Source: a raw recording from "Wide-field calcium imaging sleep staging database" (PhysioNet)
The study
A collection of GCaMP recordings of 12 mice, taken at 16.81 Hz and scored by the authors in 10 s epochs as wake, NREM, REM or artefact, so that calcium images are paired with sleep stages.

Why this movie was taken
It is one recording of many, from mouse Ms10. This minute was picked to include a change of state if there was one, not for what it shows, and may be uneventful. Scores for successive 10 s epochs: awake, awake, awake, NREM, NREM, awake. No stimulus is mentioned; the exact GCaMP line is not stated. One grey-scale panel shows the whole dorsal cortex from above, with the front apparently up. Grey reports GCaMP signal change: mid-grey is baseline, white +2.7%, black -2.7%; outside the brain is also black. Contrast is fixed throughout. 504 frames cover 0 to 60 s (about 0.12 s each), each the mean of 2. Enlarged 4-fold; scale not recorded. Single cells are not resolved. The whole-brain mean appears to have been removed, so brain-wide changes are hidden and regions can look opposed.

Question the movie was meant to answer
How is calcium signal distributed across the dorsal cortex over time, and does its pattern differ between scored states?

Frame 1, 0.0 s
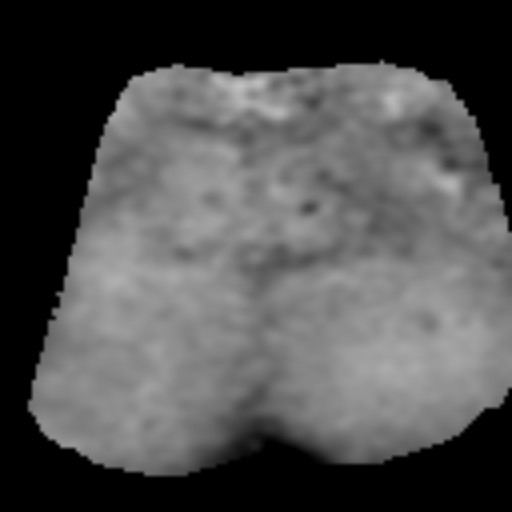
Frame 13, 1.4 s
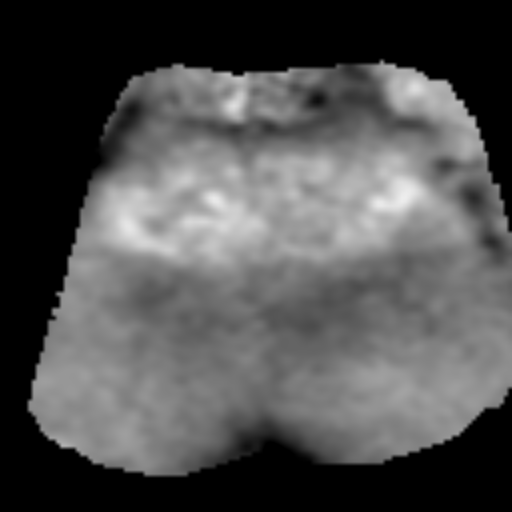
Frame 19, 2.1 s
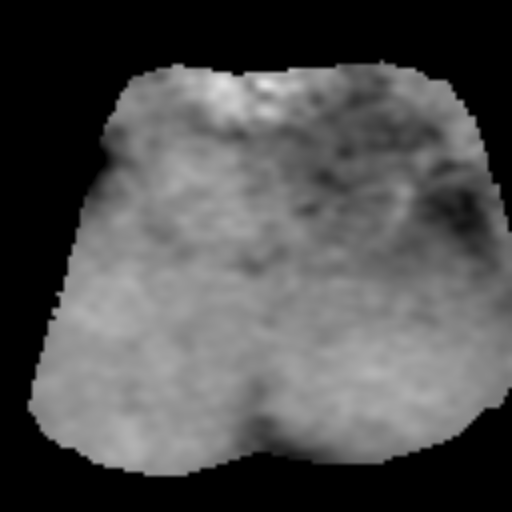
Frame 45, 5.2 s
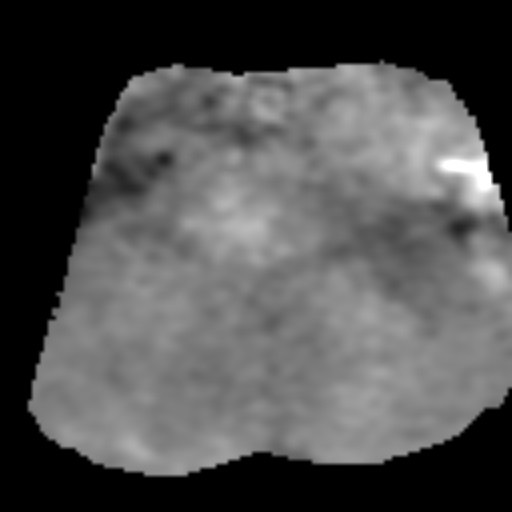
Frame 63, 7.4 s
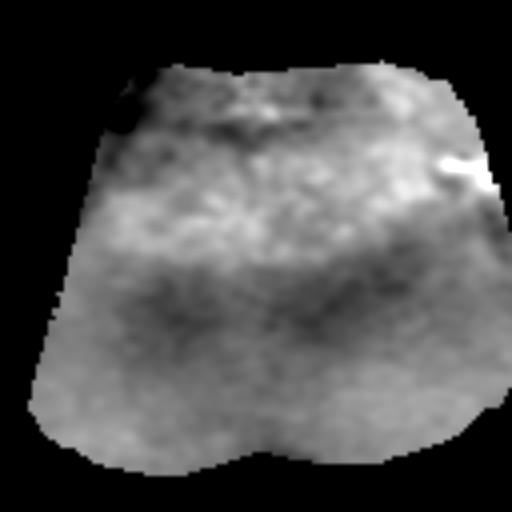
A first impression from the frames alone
Tissue with little neural signal may reveal the removed brain-wide calcium signal with its sign reversed. Established logic: if one mean is subtracted everywhere, a pixel with no neural signal should show minus that mean. Seen in frames: the rim and posterior midline edge are bright during deep parietal troughs (28.9, 48.0, 52.2, 58.7 s), whereas the posterior notch is dark at 0.0 to 2.1 s and the frontal vein and midline are dark around 7.9, 16.7 and 29.8 s. Inference: some of what the notes call displacement could be the hidden global signal, low during the troughs and high near or after bursts. That would suggest that troughs coincide with brain-wide drops. The sites do not always agree (the notch is dark without the vein at 0.0 s; the vein is dark at 29.8 s with a near-neutral notch), so displacement or blood volume must also contribute.

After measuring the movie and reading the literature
Vein and brain edges share no single signal
In this mouse brain movie the brain's rear rim often brightens when the parietal cortex darkens, but the frontal vein tends to darken about half a second later and the rear notch drifts and jumps, so these sites do not act as matching upside-down copies of the removed brain-wide signal, although a weak copy at the rim, or in another mouse, cannot be excluded.

The test that would decide this, comparison with the brain-wide mean before removal, cannot be run on these movies. What can be tested is whether supposedly silent sites agree, as they should if each shows minus one removed mean.

The named frames look as described: bright notch and rims in four parietal troughs, and a dark vein at 7.9, 16.7 and 29.8 s. But those four troughs were picked. Over all 23 troughs each posterior rim brightens in 17, the notch in only 14 and the posterior midline in 3.

The sites do not share one trace. Seven of 21 pairs are negative. The common component is 0.03 to 0.09% depending on which pairs are used, against about 0.37% in parietal cortex. A small common signal is therefore not excluded, and opposing local signals could mask a larger one.

The vein has its own timing. Relative to flanking tissue it is lower 0.6 s after 20 of 23 troughs, r = 0.79 at +0.59 s. Fully awake fc2 repeats this (18 of 24, r = 0.77); fc12 (6 of 18) and fc11 (15 of 27) do not. The lag map has vessel shape in main and fc2. Incompletely corrected blood absorption is the likeliest cause, but that is inference. The vein region was chosen from dark-vein frames of this movie; fc2 is an independent check. A uniform subtraction cancels in vein minus flank, so it cannot create this lag, though a silent vein beside active tissue could still carry a delayed global signal.

The notch drifts and steps. Twelve steps carry 43% of its frame-to-frame variance; 6 of 12 had opposite steps elsewhere, but margins also moved with it. Movement is plausible, not shown.

The rim is where the proposal survives: zero-lag opposition, r about -0.5 posteriorly. Removal of the mean could itself produce this, since negative correlations must then appear somewhere.

Other mice cut against my reading. In Ms5 all nine midline and edge sites oppose parietal cortex at zero lag in both states, up to r = -0.86, as the reader would predict, though 6 to 9 of 36 site pairs are still negative and amplitudes differ several-fold. Ms9 is mixed. Neither shows the delayed vein.

So in this movie vein and notch are not reliable readouts of the hidden mean, and troughs cannot be called brain-wide drops. Two-frame averaging and the 60 s excerpt should not create the vein lag, but mean removal, masking and edge optics could create the rim effect. Nearest opened paper: PMC5003860.

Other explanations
(a) All sites silent and showing minus the mean: about 5%. It predicts one trace; 7 of 21 site pairs are negative, mean r about 0.11. Common SD: 0.03% from 13 distant pairs I chose (bootstrap upper 0.07%), 0.05% with local cortex regressed, 0.09% from all 21 pairs; parietal SD is about 0.37%. Other Ms10 movies give 0.08-0.10% (uppers 0.08-0.14%). Injected 0.1, 0.2 and 0.3% were recovered as 0.103, 0.203 and 0.300%. So a small common signal is not excluded, and opposing local signals could hide a larger one.
(b) Minus the mean at the rim only: about 20%. For: zero lag, main and fc2. Against: left rim r -0.15; the left posterior rim instead opposes frontal cortex in fc12 and fc11 (-0.52, -0.57).
(c) Evidence FOR the reader, from Ms5: anterior sinus, pole and notch oppose parietal at zero lag (r -0.80, -0.78, -0.66 in NREM; -0.86, -0.78, -0.84 in REM), sinus minus flank -0.85. Against a common copy there too: 9 and 6 of 36 pairs are negative and site SDs range from 0.06 to 0.39%. In Ms9 the sinus opposes parietal in wake (about -0.55) but hardly in NREM (-0.21, +0.16, -0.09), and rims turn positive in wake. No 0.59 s vein-like lag was found in Ms5 or Ms9, so the vascular account is not general.
(d) Vein equals minus a mean that lags frontal activity: about 10-15%. Vein minus flank was smaller in NREM than wake in main (0.22 v 0.36%) and fc12 (0.18 v 0.30%), but larger in fc11 (0.22 v 0.17%).
(e) Regression instead of subtraction: undecidable; both leave zero mean (algebra).

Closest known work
Nearest: PMC5003860 (opened), wide-field optical mapping of GCaMP: haemoglobin absorption contaminates fluorescence, surface vessels stand out, correction is judged by minimal vessel artefacts. Differs: not about mean removal or this dataset. Left over: only the measured 0.59 s vein lag in 2 of 4 Ms10 movies, a detail rather than a new finding.
PMC4923135 (opened): global signal regression forces negative correlations, and delayed signals in the sagittal sinus escape zero-lag regression. Differs: human fMRI.
PMC10592480 (opened): vessel-like artefacts, and midline motion not fully corrected, in awake wide-field imaging. Differs: different indicator.
PMC6284571 (opened): large-vessel signal as physiological noise; global signal regression discussed. PMC8608657 (opened): PCA and ICA removal of haemodynamic components. Neither reads a sign-reversed mean.
PMC7758068 (abstract only): haemodynamics in NREM and REM.

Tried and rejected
Zero spatial mean to tell subtraction from regression: both give it. Decile averages for the notch (positive in fc12 and fc11): not borne out by event counts (8/18, 14/27), so I withdraw my earlier statement that notch brightening repeats. Ms9 bright spot as a non-neural reference: it drifts, agrees weakly with the anterior sinus in NREM (0.40), opposes it in wake (-0.52). Out-of-brain pixels are blacked out.

